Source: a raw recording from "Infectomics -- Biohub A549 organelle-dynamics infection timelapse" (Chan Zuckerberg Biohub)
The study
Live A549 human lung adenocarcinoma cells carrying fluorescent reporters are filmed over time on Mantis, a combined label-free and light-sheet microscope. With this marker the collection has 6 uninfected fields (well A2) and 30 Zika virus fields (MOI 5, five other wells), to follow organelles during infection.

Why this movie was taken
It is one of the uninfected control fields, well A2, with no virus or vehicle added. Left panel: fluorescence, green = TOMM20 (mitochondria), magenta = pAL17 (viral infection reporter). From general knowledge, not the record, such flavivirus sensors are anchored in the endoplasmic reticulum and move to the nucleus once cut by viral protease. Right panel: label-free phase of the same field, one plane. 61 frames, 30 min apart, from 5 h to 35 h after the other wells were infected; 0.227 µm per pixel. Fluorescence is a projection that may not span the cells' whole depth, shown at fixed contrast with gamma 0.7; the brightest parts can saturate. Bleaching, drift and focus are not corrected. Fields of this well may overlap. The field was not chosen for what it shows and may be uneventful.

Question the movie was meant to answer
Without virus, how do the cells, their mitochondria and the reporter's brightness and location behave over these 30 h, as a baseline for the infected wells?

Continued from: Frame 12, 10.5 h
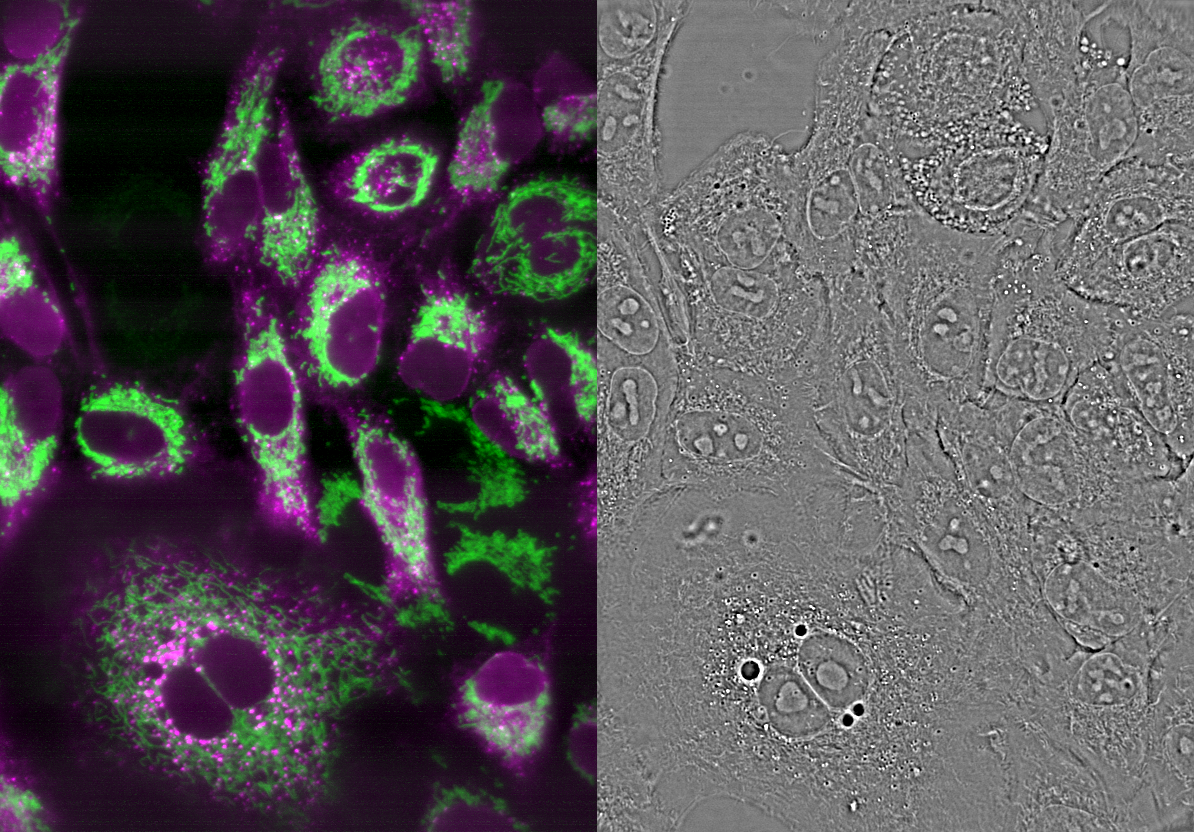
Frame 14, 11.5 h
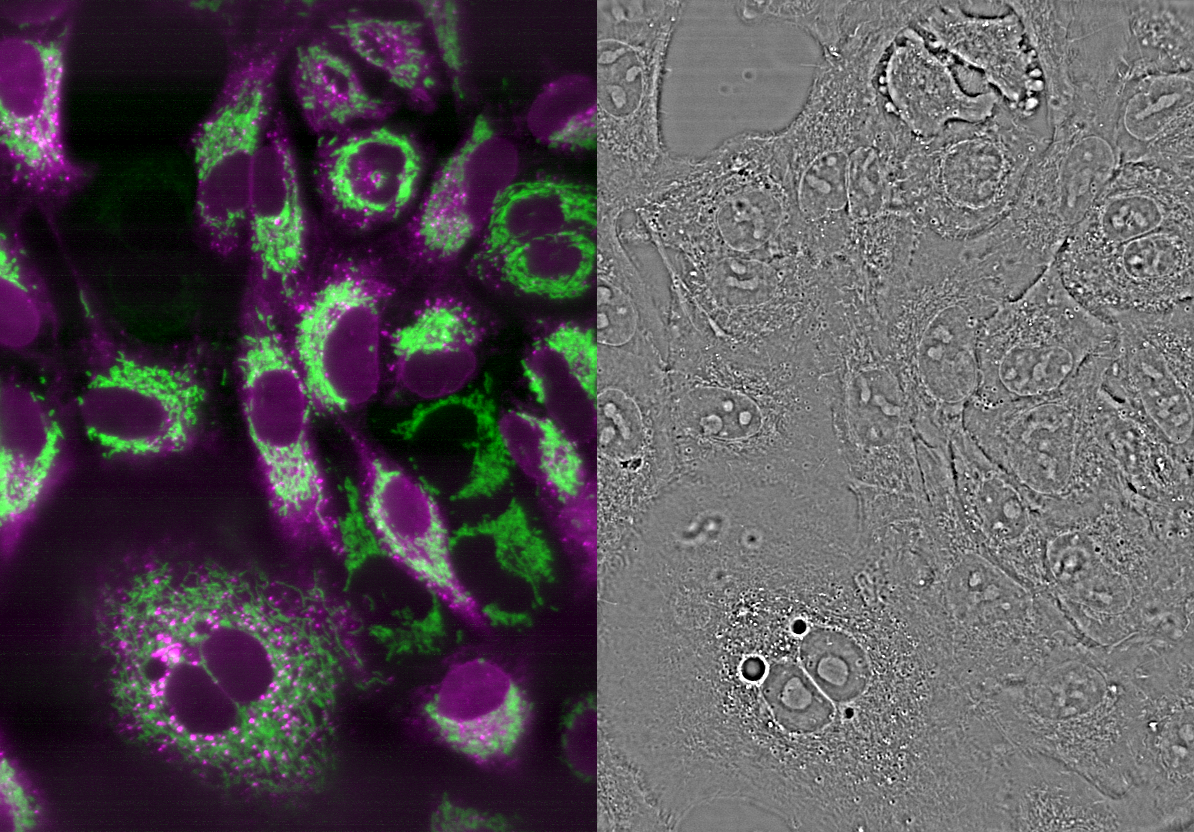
A granular cell at the top completes mitosis within an hour, without virus. At 10.5 h its mitochondria ringed a speckled pAL17 centre and its nuclear outline was already indistinct, so it may have been in prophase. By 11.0 h it is a thick, angular body held by fine retraction fibres, and by 11.5 h a cleft separates two daughters with blebbed outer edges, much like the earlier division. Each daughter has short, scattered mitochondria and pAL17 puncta but no clear smooth nucleus, so nuclear return of the reporter, seen after earlier divisions, is not yet evident. Its mitochondria-ringed neighbour stays in interphase and pushes no rounding response of its own.

The giant cell has withdrawn the mitochondrial lobe toward its neighbour, leaving a rounder network; that extension was therefore transient, not sustained spreading. Its largest globules persist, but the pair on the other side of the nuclei is now one, through fusion, displacement or focus. Other interphase nuclei keep their moderate pAL17, with no field-wide nuclear shift.

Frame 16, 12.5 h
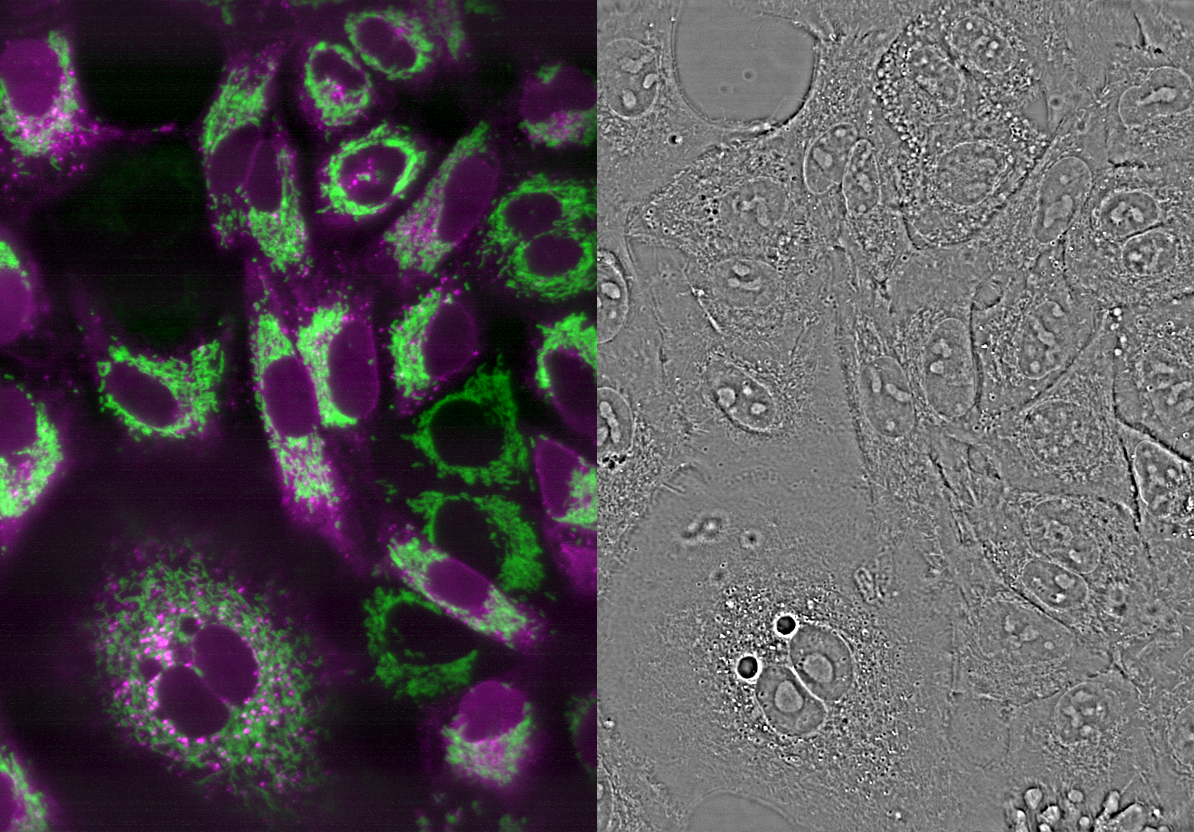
The two daughters at the top have returned to interphase within an hour of cleavage. By 12.0 h both have flattened and lost their large edge blebs, with nucleoli and a smooth nuclear pAL17 signal visible; by 12.5 h mitochondria ring each nucleus. This is the fourth division followed by nuclear return of the reporter, again favouring re-import of a soluble pool without viral protease.

A cell at the lower edge rounds up by 12.0 h, its mitochondria giving way to speckled signal, and by 12.5 h is a cluster of large blebs. Cytokinesis or apoptosis could explain this; the cell is cut by the field edge, and re-spreading would favour division.

The spindle-shaped reporter-positive cell retracts its long rear process by 12.0 h and slides between the low-pAL17 cells, probably by crawling. Their mitochondria now wrap further around the nuclei, still tubular. In the giant cell, the small globule on the far side of the nuclei is gone, through movement, consumption or focus.

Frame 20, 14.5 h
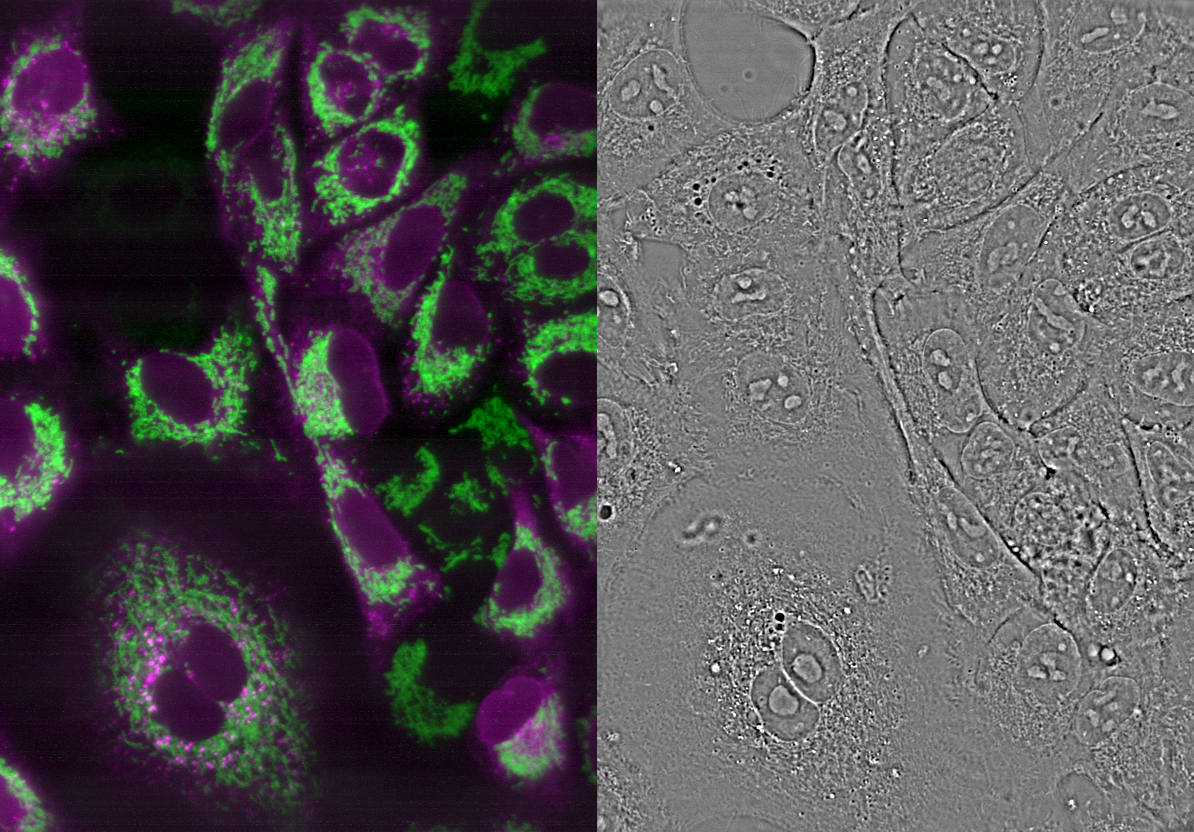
Two neighbouring cells with little pAL17 go through mitosis one after the other, so division in this control depends on neither virus nor strong reporter expression. The upper one, still flat at 12.5 h, is a ball at 13.0 h with a metaphase plate visible in phase and its mitochondria broken into short tubules and loops around it. Two blebbed daughters follow by 13.5 h, and both have flattened by 14.0 h with mitochondria gathered beside their nuclei. The lower cell shows its plate at 14.0 h and is now a blebbed mass with mitochondria in separate groups, probably in cytokinesis.

The adjacent reporter-positive spindle cell shortens and moves aside, while the long cell opposite slides past its neighbour, trailing a thin mitochondrial strand. Both keep moderate nuclear pAL17.

The giant cell's large globules shrink, from nearly 4 µm across at 12.5 h to about 2 µm at 14.5 h, one of them vanishing by 13.5 h. So quick a loss suits fluid vacuoles that empty or are broken down better than lipid droplets. The blebbed cell at the lower edge had gone from view by 13.0 h, leaving its fate unresolved.

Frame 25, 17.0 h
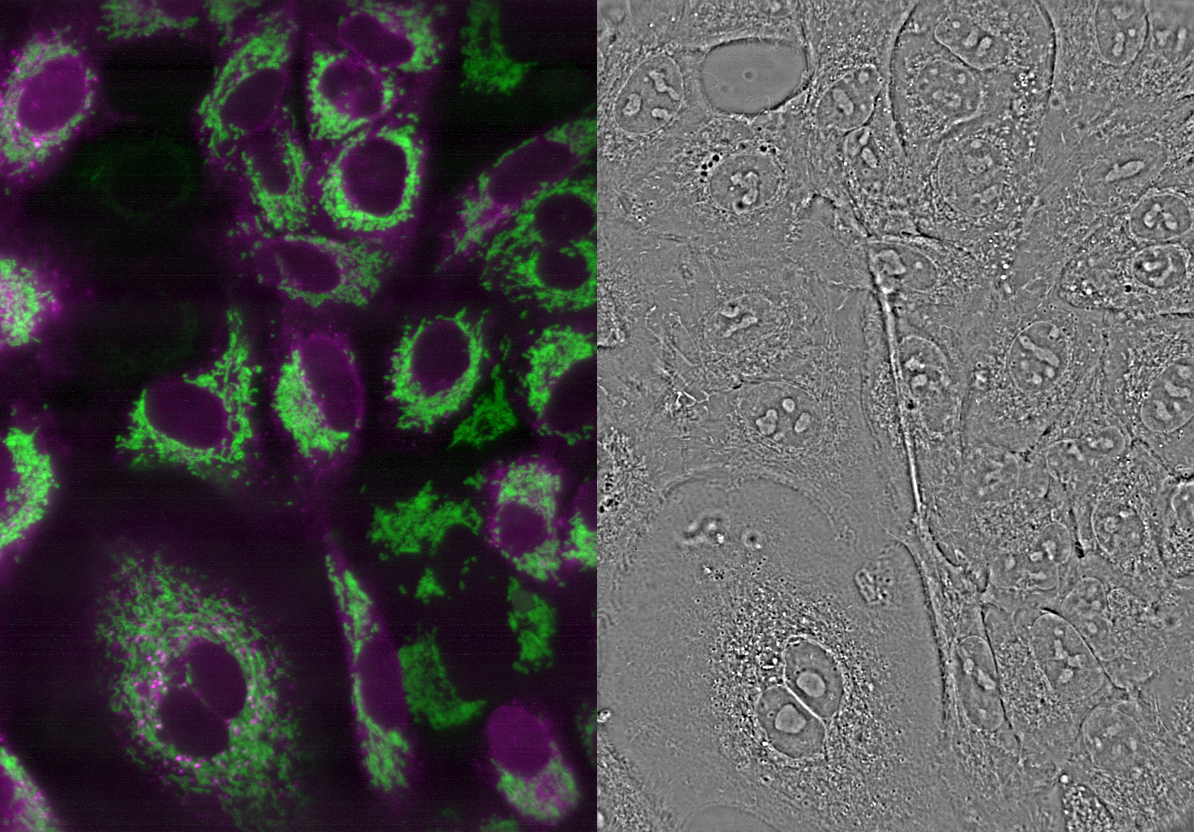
The lower of the two low-pAL17 dividers completes cytokinesis, and its daughters re-enter interphase without virus. Its scattered mitochondria assemble into two main patches: one stays beside the earlier pair, while the other moves away toward the former spindle cell, now rounder, by 15.5 h. In phase the blebbed mass has given way to flat cells with nucleoli. Regathering takes one to two hours, so fragmented mitochondria near mitosis should not be scored as infection damage.

The crowded cells also exchange neighbours. The long cell's trailing mitochondrial strand thins and disappears by about 16.0 h, probably as the process retracts, while a reporter-positive cell from the upper right, probably a daughter of the first filmed division, crawls into that place. The long cell itself slides along the giant cell's margin, its mitochondria at both ends of a narrowed nucleus, and neighbouring cells spread into the open space at the top, shrinking it.

Nuclear pAL17 stays moderate despite these shape changes. The giant cell's large vacuoles have not returned. Its reporter puncta are still visible but much fainter than in the first hours, while the thin pAL17 seam between its nuclei persists.

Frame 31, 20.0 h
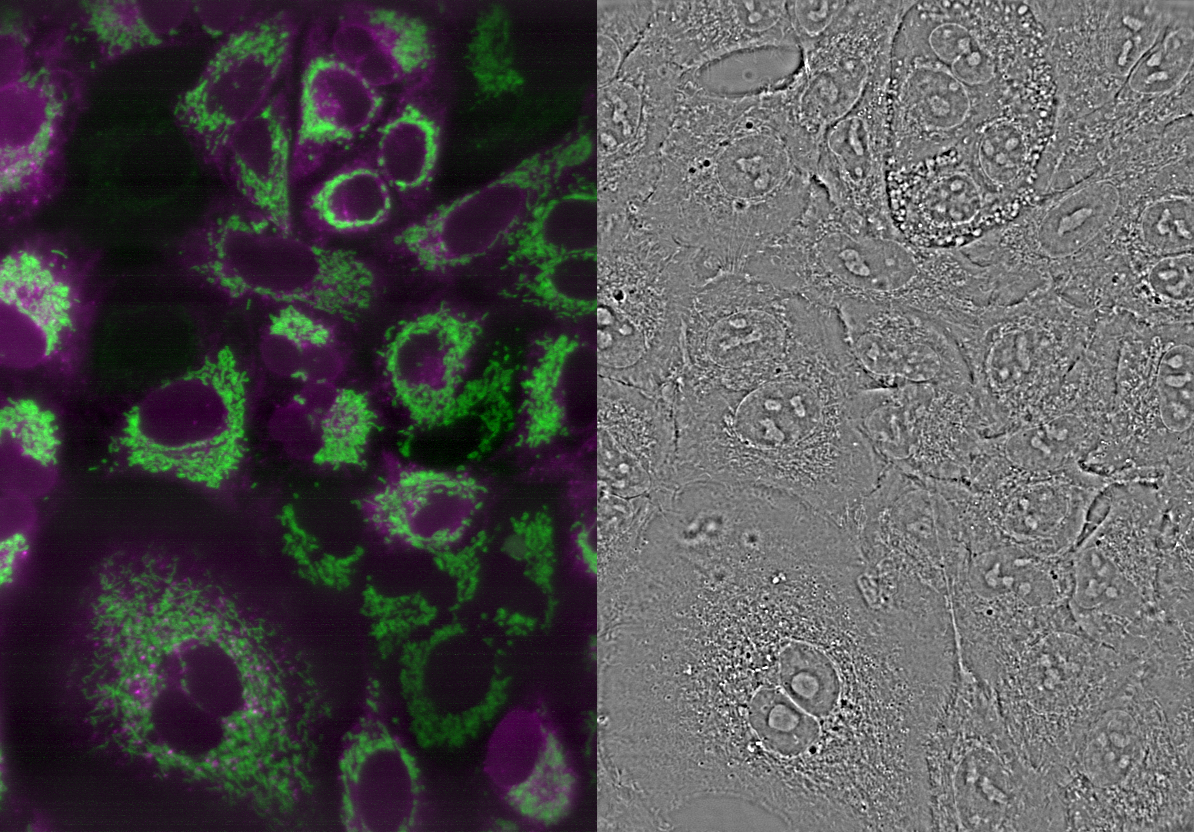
Mitosis continues without virus, now in two reporter-positive cells, including the mitochondria-ringed one that earlier stayed in interphase beside its dividing neighbour. The cell beside the low-TOMM20 pair rounds up at 18.0 h and is two cells by 18.5 h, with smooth nuclear pAL17 back by 19.0 h and mitochondria capping one side of each nucleus. The ringed cell follows half an hour later. At 18.5 h it holds bright pAL17 patches, perhaps reporter-bearing membranes gathered as the cell thickens; by 19.5–20.0 h its daughters have regained mitochondrial rings and lost most of these patches. Such transient foci are therefore also baseline. Coarse refractile granules now crowd this pair, possibly vesicles or lipid droplets packed into smaller, thicker cells.

A left-edge cell contracts around 18.5 h and re-spreads, possibly another division cut by the field edge.

The long cell on the giant cell's margin has shortened to an oval, leaving a thin retraction fibre, while neighbours further close the open space at the top.

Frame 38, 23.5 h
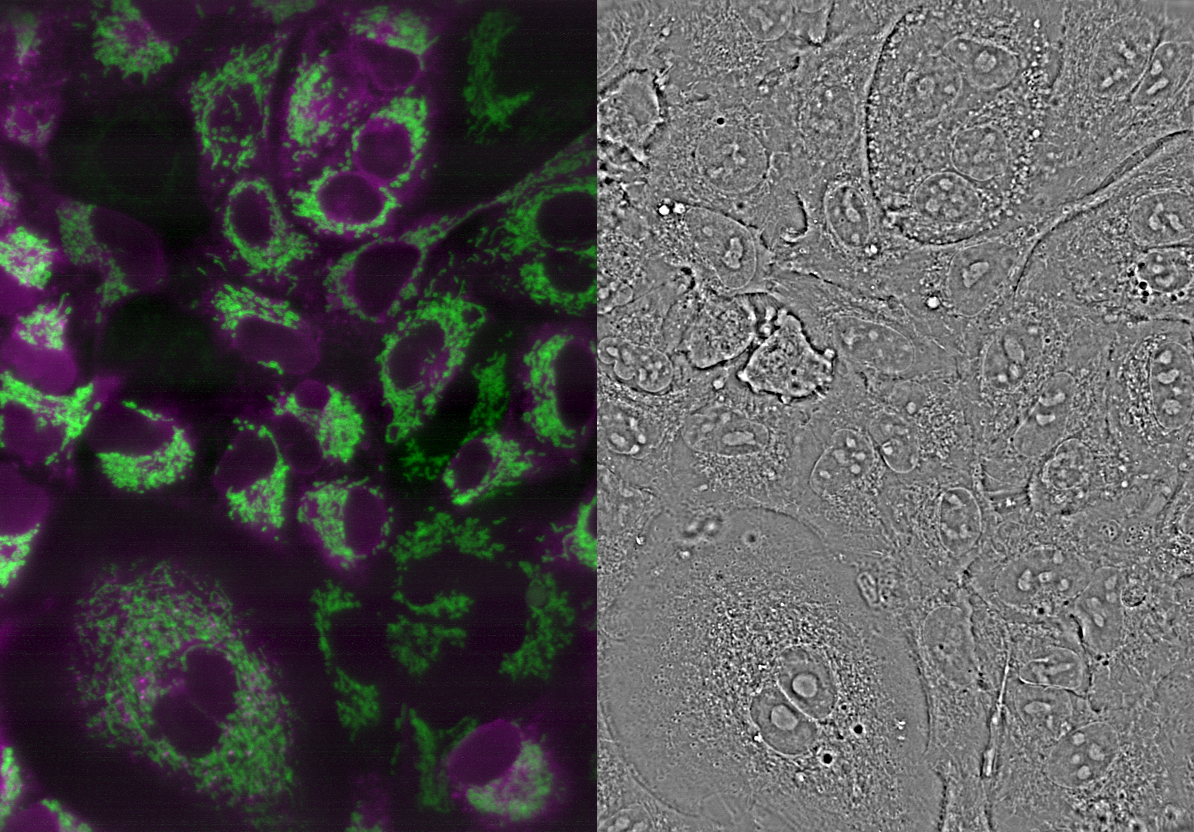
Proliferation picks up without virus: five cells divide within 3.5 h, at very different expression levels, and a sixth probably does. One low-pAL17 cell near the lower right rounds up by 20.5 h and is two by 21.0 h. The reporter-positive cell above the giant one has short, dispersed mitochondria and an indistinct nucleus at 21.0 h. By 22.0 h its two daughters each have clustered mitochondria and smooth nuclear pAL17. The former spindle cell forms two balls at 22.0 h and spreads by 23.5 h, and a left-edge cell also becomes two, their reporter patches giving way to smooth nuclear signal in one or both.

Most telling, one of the pair nearly lacking both markers contracts at 23.0 h and is two blebbed daughters at 23.5 h, so neither reporter is needed for division. Another left-edge cell loses its smooth nuclear pAL17 to speckles as it thickens at 23.0 h, as if its envelope had broken down; at 23.5 h a thick body lies apart from a second patch cut by the field edge, so it is probably dividing too.

The open space at the top has closed by 21.0 h, and the granular pair's refractile granules thin out as its cells probably flatten. The non-dividing giant cell regains a few small globules, yet its network persists.

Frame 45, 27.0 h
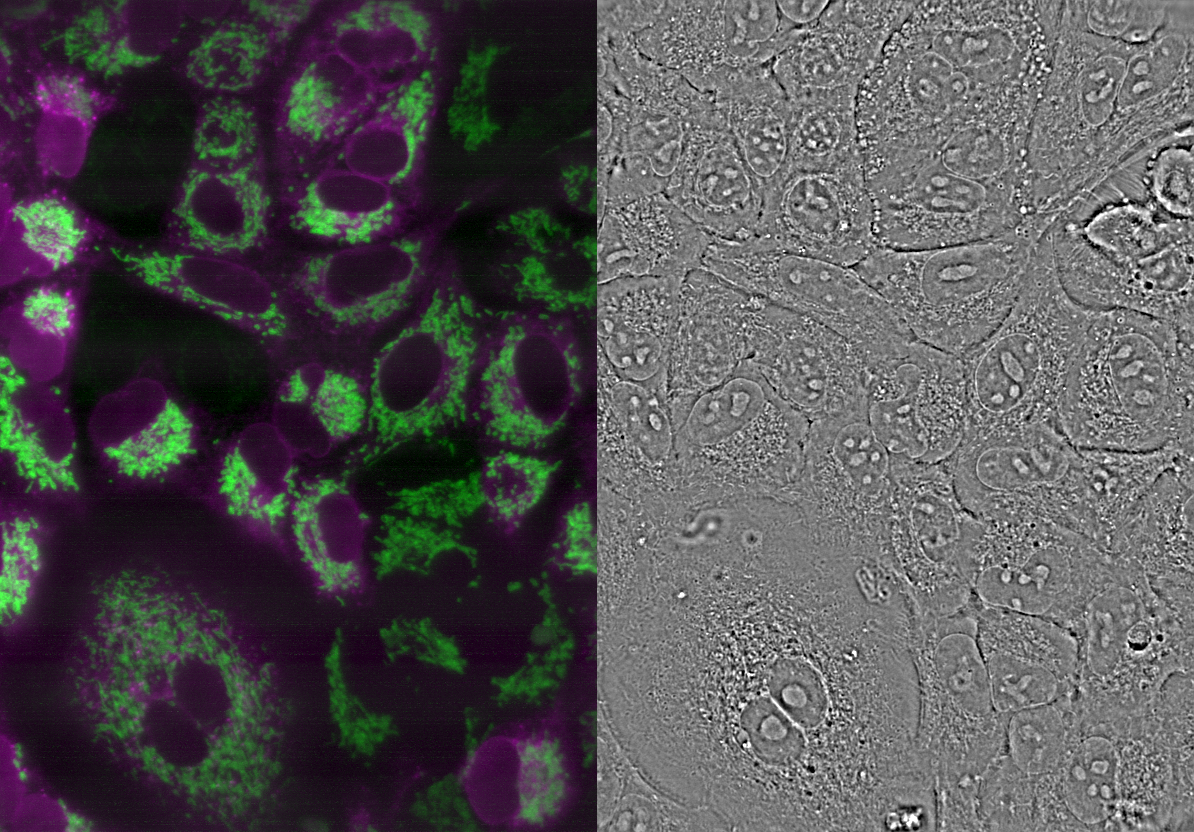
Proliferation continues without virus, and the near-markerless pair shows it best: its second cell rounds up by 24.5 h and is already two flat cells by 25.0 h, while the first cell's daughters flatten by 24.0 h. All are interphase cells with nucleoli by 27.0 h.

The reporter-poor cell at the top is in late division at 26.0 h. Its mitochondria separate into two clusters, which by 27.0 h loosely ring two nuclei, confirming that post-mitotic gathering takes about an hour. The nucleus just below it stays in interphase within its own mitochondrial ring, so the elongated strip they came from was two cells.

The two close nuclei at the right edge also prove to be separate cells. Only the upper nucleus loses its outline at 26.5 h, as its cell rounds up on retraction fibres; by 27.0 h that cell is two thick, blebbed daughters. The lower nucleus keeps its envelope, nucleoli and surrounding dark globules throughout. Nuclei sharing one cytoplasm usually enter mitosis together, so this is an ordinary two-way division beside an interphase neighbour.

The thickened left-edge cell has flattened by 24.0 h, with a smooth nucleus and a second smooth pAL17 patch at the field edge, probably its sister. Left-edge neighbours pack mitochondria into compact caps beside smooth pAL17 nuclei, an uninfected look-alike for perinuclear collapse. The giant cell's two distinct globules shrink, leaving small ones, and its network persists.

